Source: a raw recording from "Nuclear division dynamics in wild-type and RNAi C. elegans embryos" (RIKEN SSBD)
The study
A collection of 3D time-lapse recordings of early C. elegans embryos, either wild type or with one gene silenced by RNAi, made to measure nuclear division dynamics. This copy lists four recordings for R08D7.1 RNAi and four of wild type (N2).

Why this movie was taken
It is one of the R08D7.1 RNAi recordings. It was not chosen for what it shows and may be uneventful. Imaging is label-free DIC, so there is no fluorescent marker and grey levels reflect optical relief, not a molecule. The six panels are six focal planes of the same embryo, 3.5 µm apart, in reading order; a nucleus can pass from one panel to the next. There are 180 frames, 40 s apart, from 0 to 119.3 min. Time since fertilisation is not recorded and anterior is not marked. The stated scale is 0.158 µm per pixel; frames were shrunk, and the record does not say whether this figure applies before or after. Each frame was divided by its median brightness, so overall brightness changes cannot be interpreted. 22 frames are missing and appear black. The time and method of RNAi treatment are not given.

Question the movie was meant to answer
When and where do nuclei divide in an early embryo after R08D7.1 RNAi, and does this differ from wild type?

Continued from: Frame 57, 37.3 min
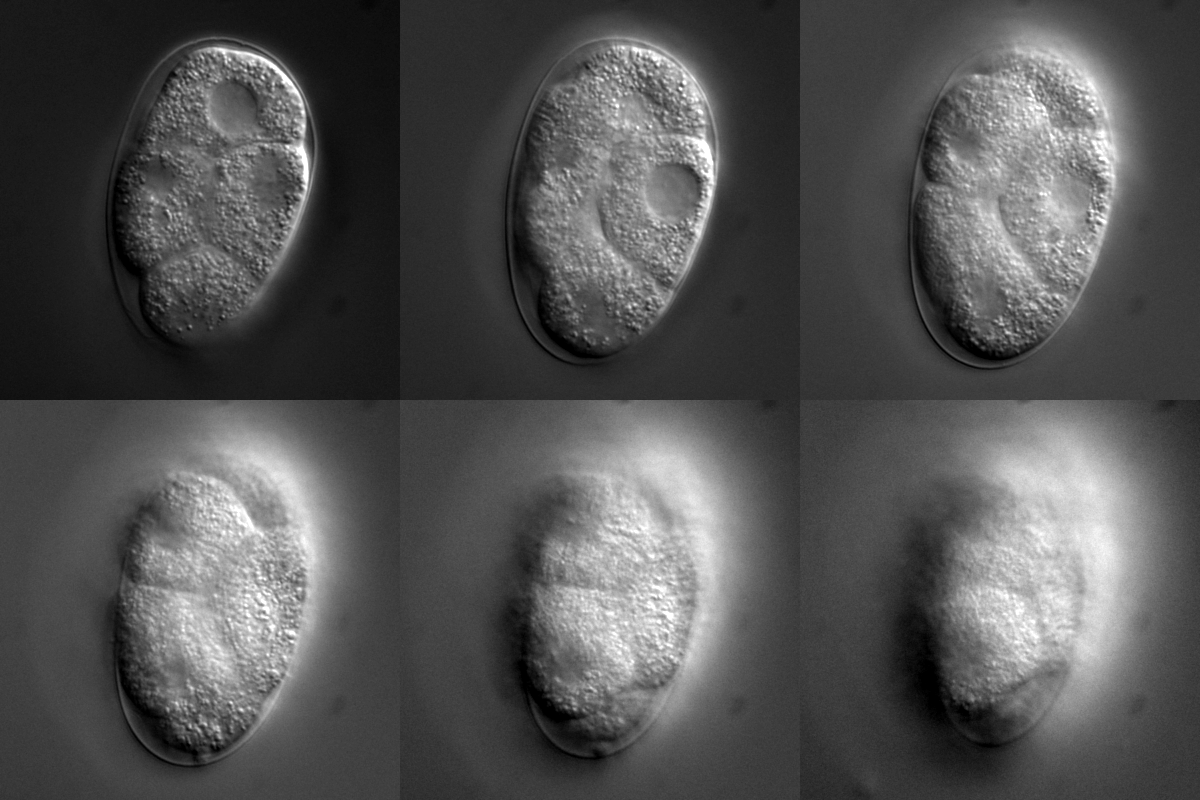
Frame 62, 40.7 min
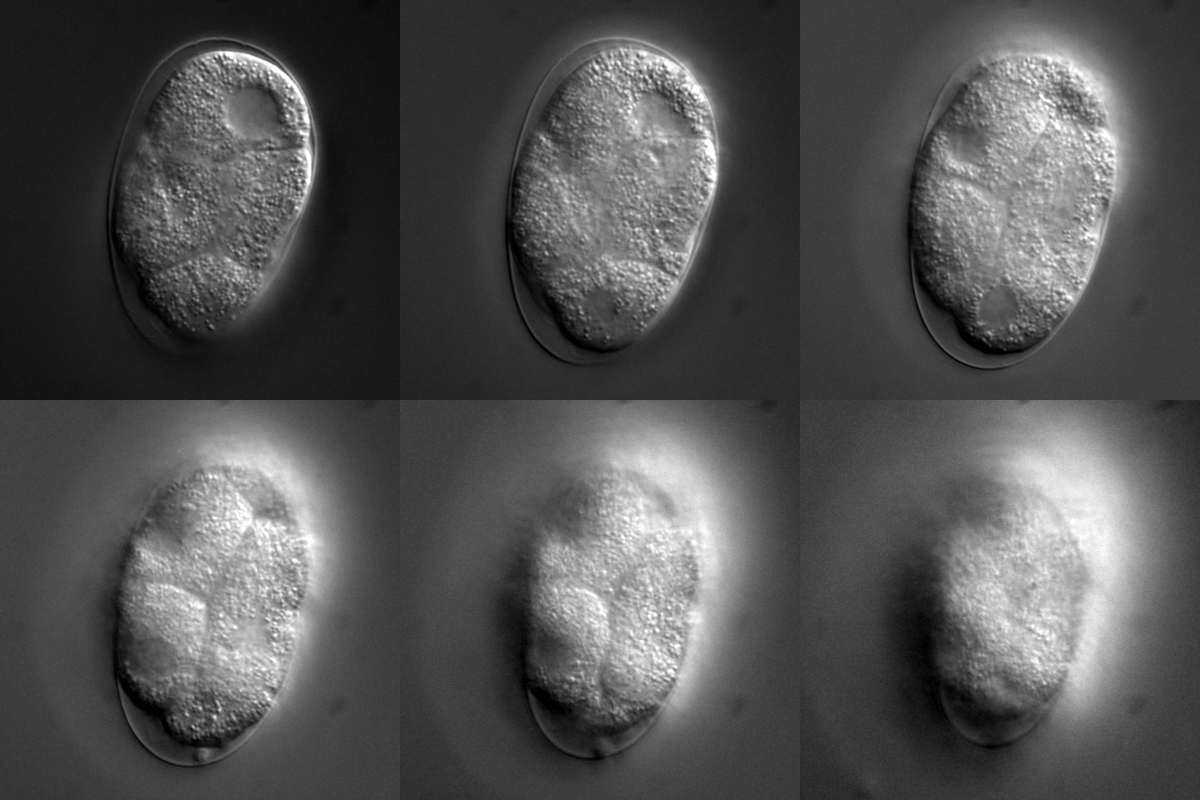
The embryo is completing the AB-lineage divisions while EMS follows into mitosis, making a probable six-cell stage. At the anterior end, beside the polar body, ABa's shallow daughter re-forms a round nucleus by 40.0–40.7 min. From 38.7 min a deeper cell rounds up just anterior to the shifted ABa–ABp boundary and by 40.7 min has a sharp edge and a pale, probably nuclear, zone. It is probably ABa's deep daughter, presumptive ABar if shallow is left; it lies posterior to its sister, fitting the chiral skew. A smaller clear patch just behind that boundary is probably the nucleus of ABp's deep daughter, tucked toward P2.

EMS's nucleus, sharp at 37.3 min, fades by 39.3 and is gone by 40.0, so its envelope has probably broken down. Its spindle axis is not readable. P2, filling the posterior end, still has a large, crisp, round nucleus in the shallowest plane, so it remains last. This AB, EMS, P2 order matches wild type.

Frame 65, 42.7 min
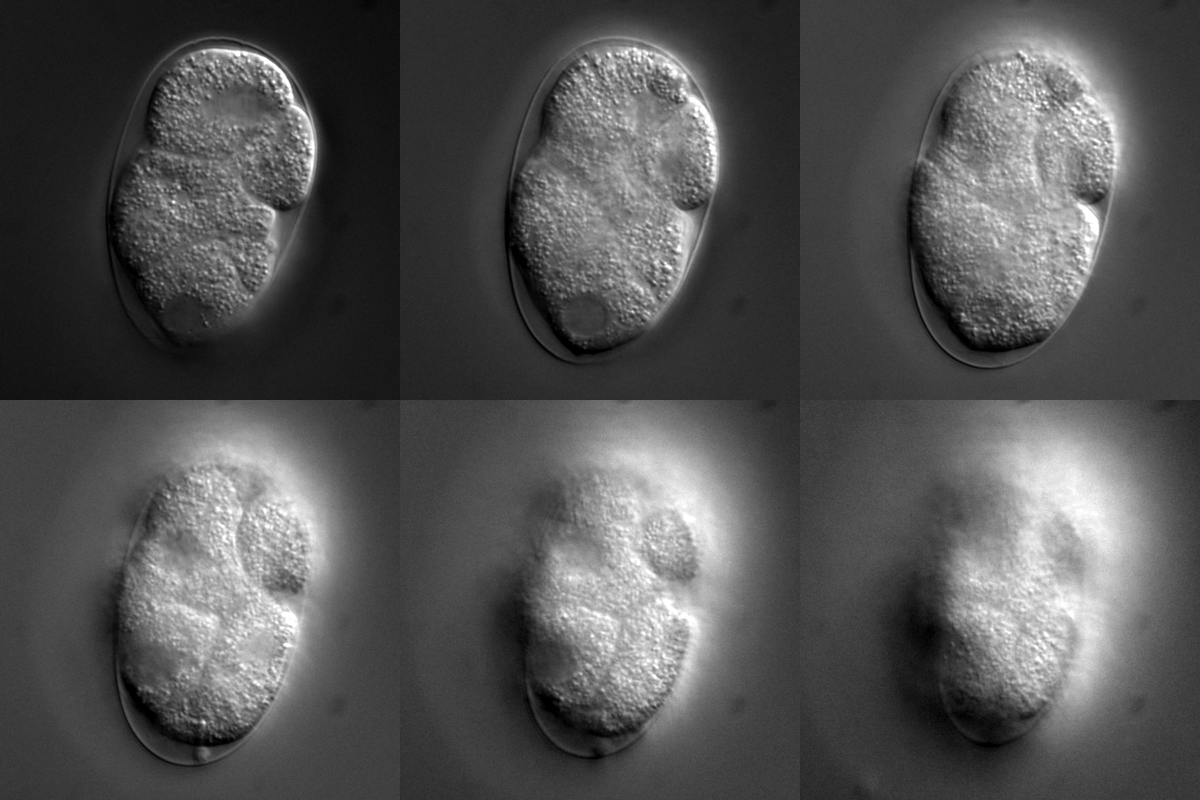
EMS is in cytokinesis, bringing the embryo to about seven cells, and its previously unreadable division axis is now clear. A gap opens on EMS's free side by 41.3 min, becomes a sharp notch by 42.0 and cuts deeper by 42.7. It separates a smaller, rounded posterior cell beside P2, presumptive E, from a larger anterior one, presumptive MS, though a remaining connection cannot be excluded. In wild type, Wnt and SRC-1 signalling from P2 align this spindle anteroposteriorly, and the daughter touching P2 becomes the endodermal precursor [PMC11030239]; the axis and contact fit, but fate is not visible. E probably rounds under cortical tension, and a flattened clear zone within it is probably its spindle pole or reforming nucleus.

P2 has now entered mitosis too. Its nucleus is crisp at 40.7 min, softens at 41.3 and gives way from 42.0 min to an elongated clear zone without an outline, probably its spindle. P2 thus follows EMS by about two minutes, a short lag like wild type's. At the anterior tip the shallow ABa daughter keeps a crisp, enlarging nucleus and stays in interphase.

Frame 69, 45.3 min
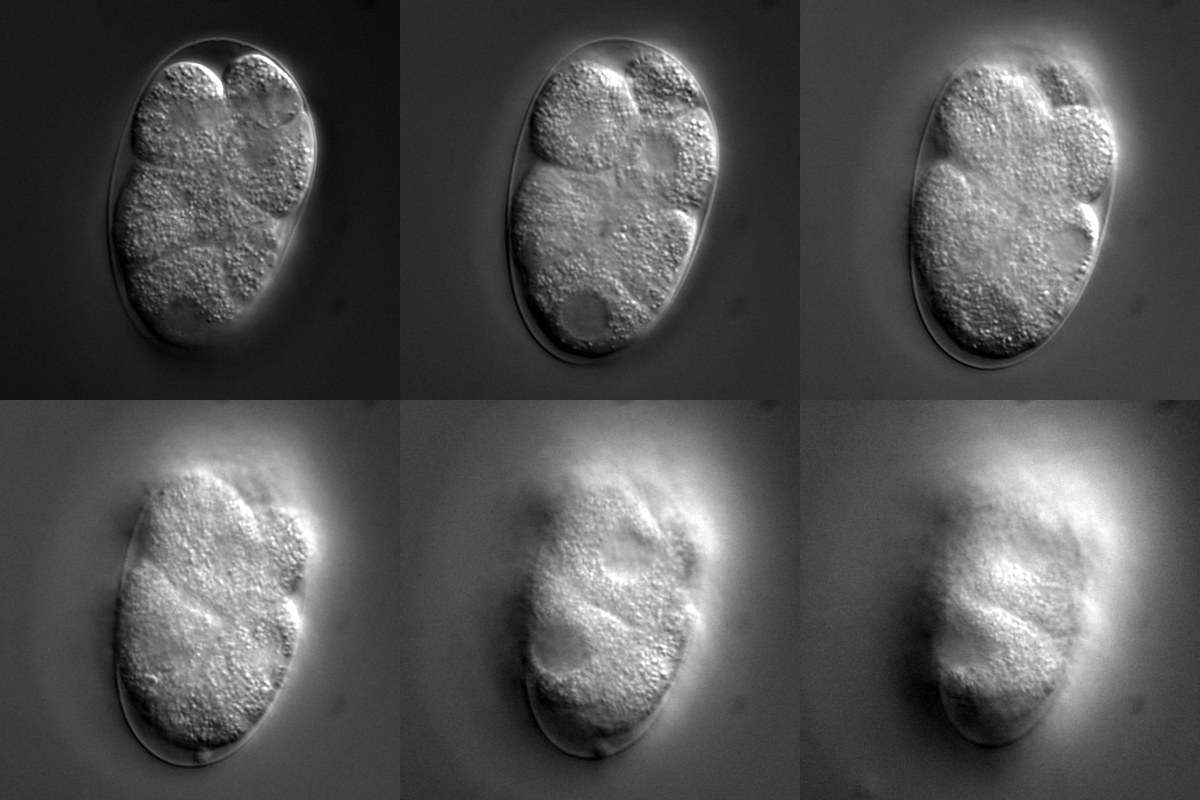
P2 divides and completes the eight-cell stage while EMS's daughters return to interphase. A faint dent appears at the posterior end over P2's elongated clear zone at 44.0 min, deepens by 44.7 and by 45.3 splits the cell into two lobes in the shallowest plane. This furrow comes about three minutes after EMS's. The smaller lobe, beside E, is presumptive P3; the larger, on ABp's side, is presumptive C, consistent with the unequal division that keeps the germ line in the smaller daughter in wild type. The clear zone rounds into a reforming nucleus on C's side, while P3's is still a flat, indistinct patch.

In presumptive E a crisp nucleus is plain by 44.7 min, so its envelope has probably reassembled. Presumptive MS shows a clear zone beside its free edge from 44.0 min, probably its own reforming nucleus. E also retreats from the deep planes and becomes more prominent in shallower ones, probably as P2's division reshapes the posterior end. The anterior ABa daughter keeps its large, intact nucleus, so the AB cells remain in interphase.

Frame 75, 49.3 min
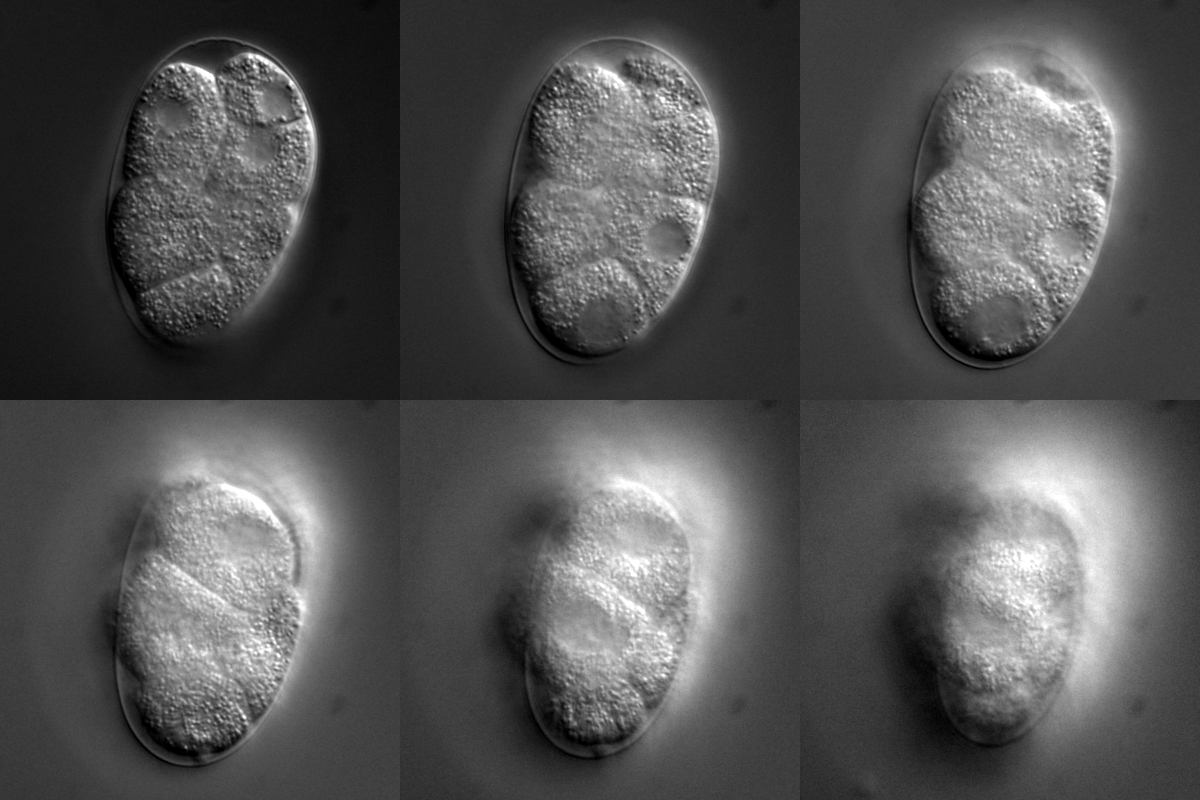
The embryo is in an eight-cell interphase, with no new division visible over these four minutes. Seven nuclei can be counted: three shallow ones at the posterior, in C, P3 and E, MS's beside EMS's former furrow, the shallow ABa daughter's at the anterior tip, and two in the deeper planes, probably those of the deep ABa and ABp daughters. The eighth cell, the shallow ABp daughter, shows only a faint clear area. P3's lobe, without a clear nucleus at 45.3 min, now holds a small crisp one, so both P2 daughters have rebuilt their envelopes.

MS's flattened clear zone has rounded into a sharp nucleus, probably through envelope reassembly and import. E's nucleus has shifted shallower, and the deep ABa daughter's has moved from the cell edge inward, probably by microtubule-based centring. The anterior AB nucleus is large and moves deeper, about twelve minutes after this lineage's last division, so it is probably nearing its next mitosis. The order of divisions up to eight cells matches wild type.

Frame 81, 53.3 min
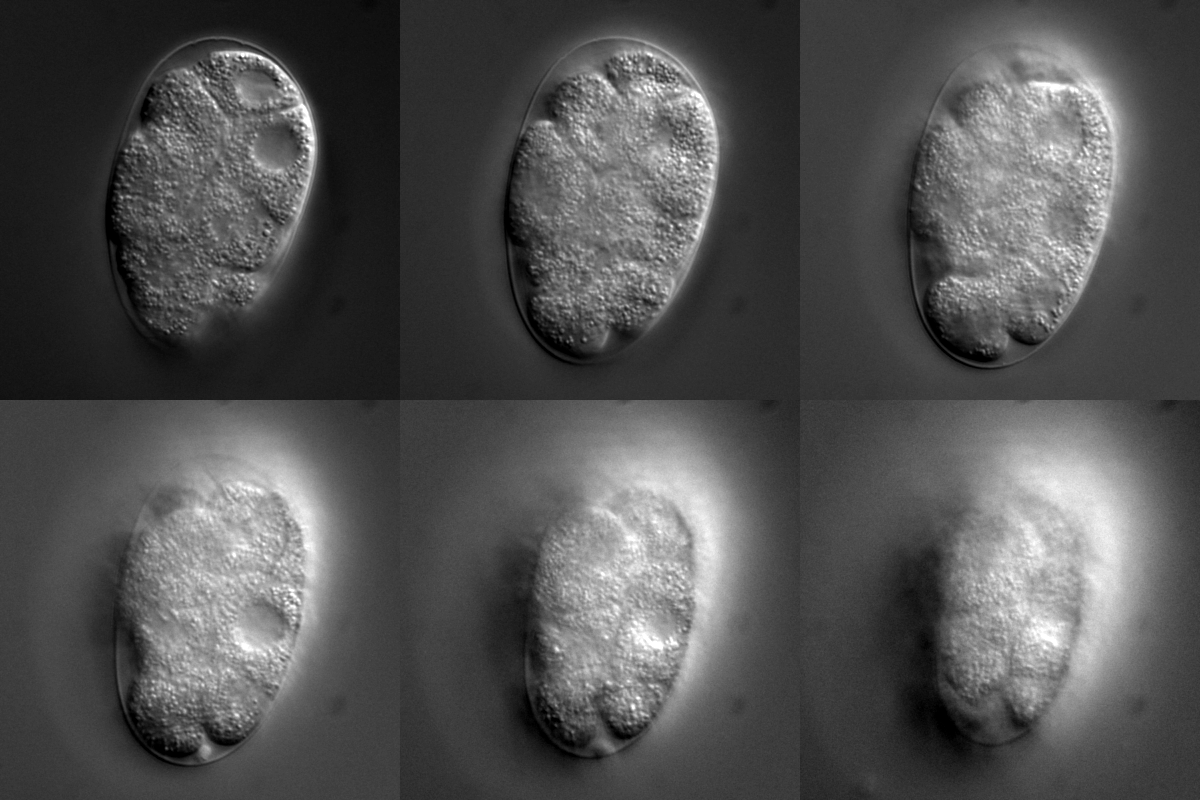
The four AB cells divide nearly together while the P1-derived cells wait in interphase. At the anterior tip the shallow ABa daughter's nuclear outline softens by 50.0 min and is gone by 51.3, so its envelope has broken down. The deep AB nuclei fade over the same minutes, and the faint clear area in the shallow ABp daughter becomes paired patches, probably spindle poles. A notch opens at the anterior tip, beside the polar body, at 52.7 min and by 53.3 cuts deeply through several planes; new clefts elsewhere, including between C and the dividing ABp daughter, mark the other AB cells' shape change. This follows the previous AB division by about 17 minutes, a little longer than the interval before it.

C, P3, E and MS do not join in. P3 and E keep crisp nuclei in the shallowest plane and MS keeps one deeper; E's and MS's have shifted, probably pushed by their dividing neighbours. C's nucleus is only flattened, probably squeezed. This separation, with AB ahead of MS, E and the P2 daughters, is the wild-type order.

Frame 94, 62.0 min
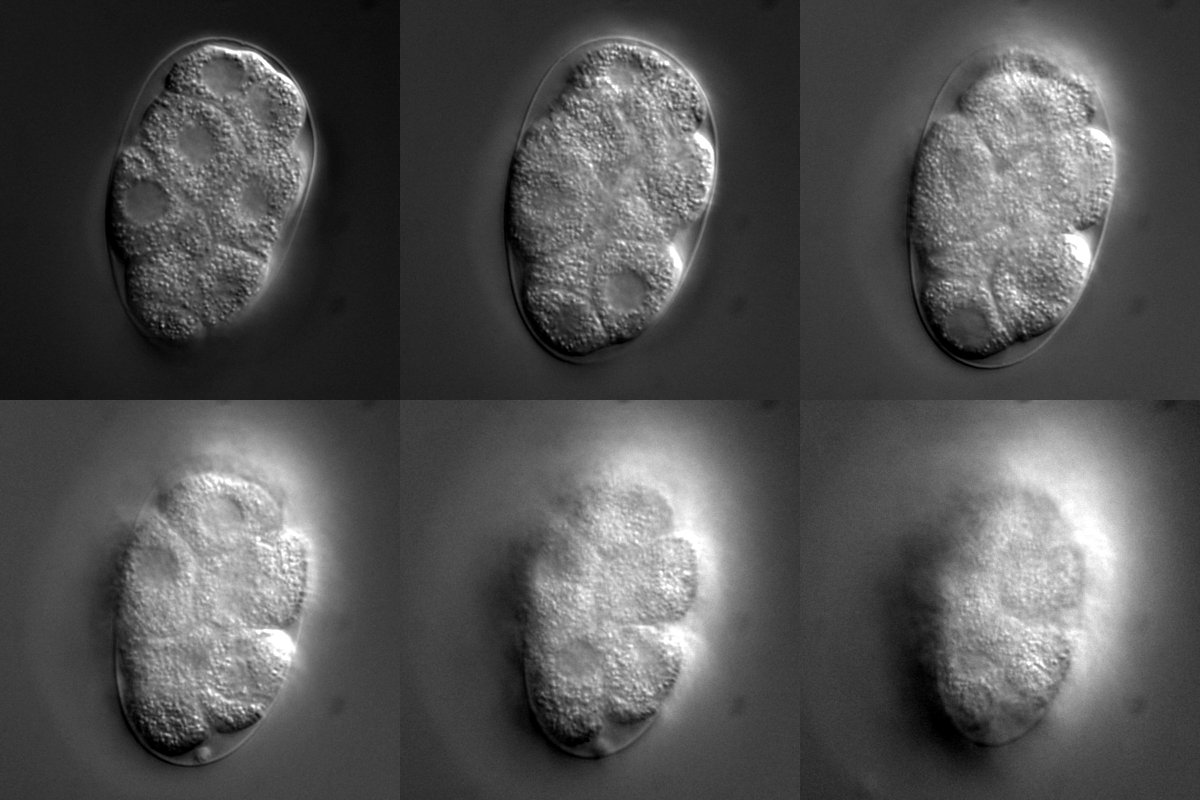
The embryo has passed through a probable twelve-cell stage, and MS and E now divide while the AB descendants are back in interphase. Round nuclei reappear in AB daughters between 56.0 and 57.3 min, and about seven are visible across the planes, close to the eight expected. The two anterior-tip AB daughters rebuild theirs from faint clear zones at 56.0 min to crisp discs by 60.6.

MS's deep nucleus fades by 57.3 min and is gone by 59.3, leaving an elongated clear zone, probably a spindle lying anteroposteriorly. A gap opens on MS's free side by 60.0 min and deepens by 62.0, so it is probably MS's furrow. E's nucleus swells, then gives way by 60.6 min to an elongated clear zone along the same axis, and a notch now beside it is probably its furrow. E thus follows MS by about two minutes, and both lag the AB round by some eight to ten minutes, as in wild type.

P3 at the posterior tip and C in front of it keep round nuclei, so the P2 daughters remain in interphase, behind MS and E.

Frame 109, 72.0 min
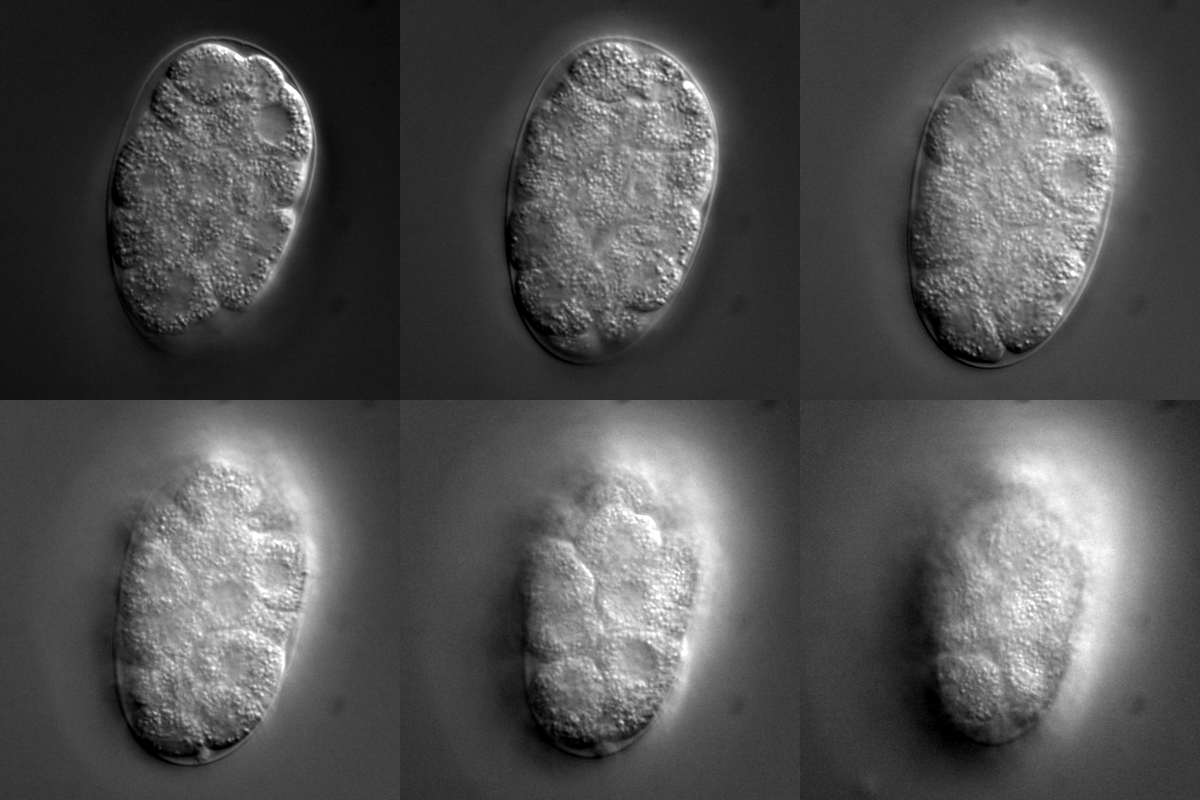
AB divides again and the remaining P2 descendants follow their own clocks, taking the embryo past the fourteen cells formed when MS and E divided. The nucleus in presumptive C softens at 63.3–64.0 min and is gone by about 65, giving way to elongated streaks that fit a spindle; its daughters are hard to resolve. This comes while AB nuclei are intact, so C is out of phase with them, as in wild type.

The AB cells keep large, crisp nuclei to about 69 min, including the two at the shallow flanks, which are gone or indistinct by 70.6. A long cell on the deep flank at 70.6 min is partly cleft by 72.0, and new indentations scallop the surface and the anterior tip, fitting AB furrows about 18 min after the last round. P3's nucleus at the posterior tip fades from 69.3 min, stretches across its cell by 70.6, and a first notch is visible at 72.0, so P3 is probably dividing into D and P4.

Nuclei on the former EMS side, posterior and deep, stay sharp. They are probably E and MS daughters in interphase. The gap beside MS closed by 66.6 min, probably as its daughters adhered.

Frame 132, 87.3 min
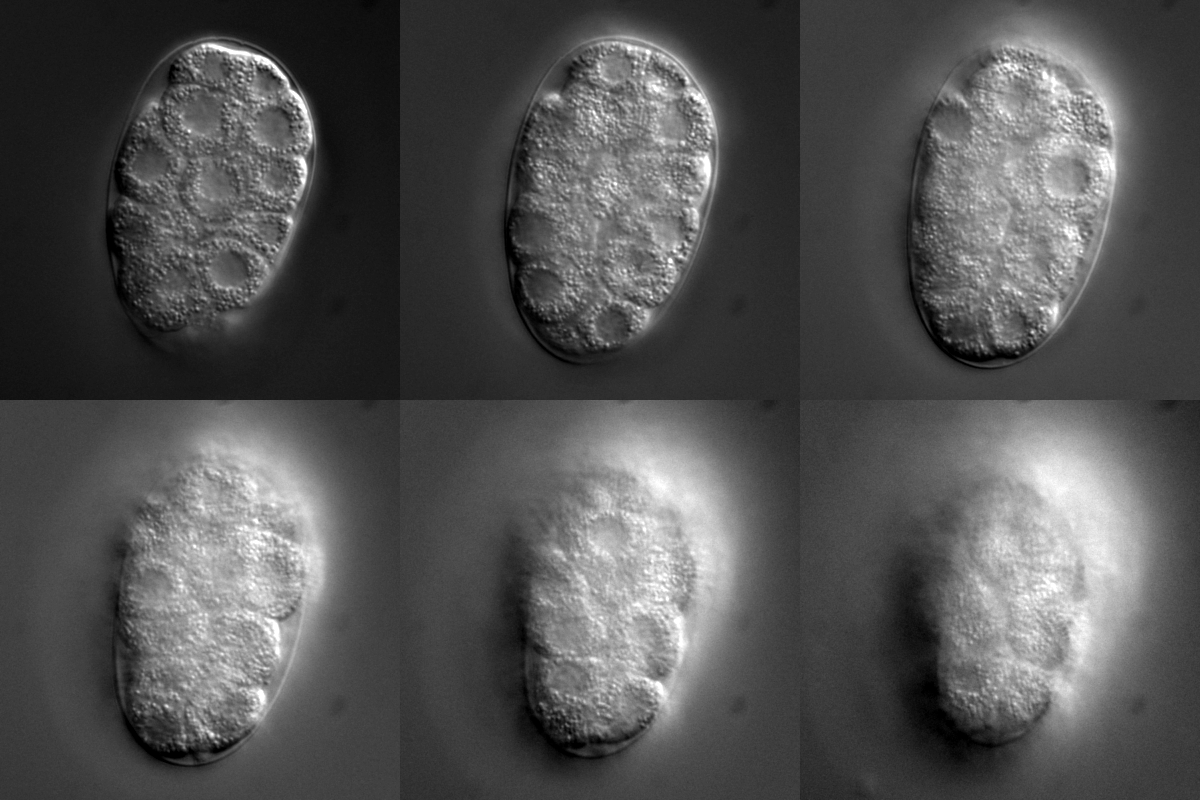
The AB descendants have finished the mitosis under way at 72.0 min and are deep in interphase, bringing the embryo to roughly 24 cells. P3's cleavage completes first: by 73.3 min the notch at the posterior tip is a deep cleft, giving presumptive D and P4. The partly cleft cell on the deep flank resolves too: one half regains a round nucleus by 74.6 min and both have one by 80.0. Shallow nuclei reappear by 77.3 min and enlarge, many crisp by 87.3, probably through import and DNA replication. At the anterior tip, two nuclei side by side by 84.6 min are probably AB descendants shifting in depth.

Two large nuclei on the posterior ventral side persist throughout, fitting Ea and Ep, whose cycle lasts about 40 min in wild type against 22–24 min for MSa and MSp [PMC4152275]. A deep ventral nucleus farther anterior disappears by about 83 min; the cell there rounds and a gap opens under the eggshell beside it. That is some 22 min after MS divided, so MSa or MSp is probably dividing. Wild-type E cells begin to ingress at about 26 cells [PMC10081768], but ingression is not resolved here.

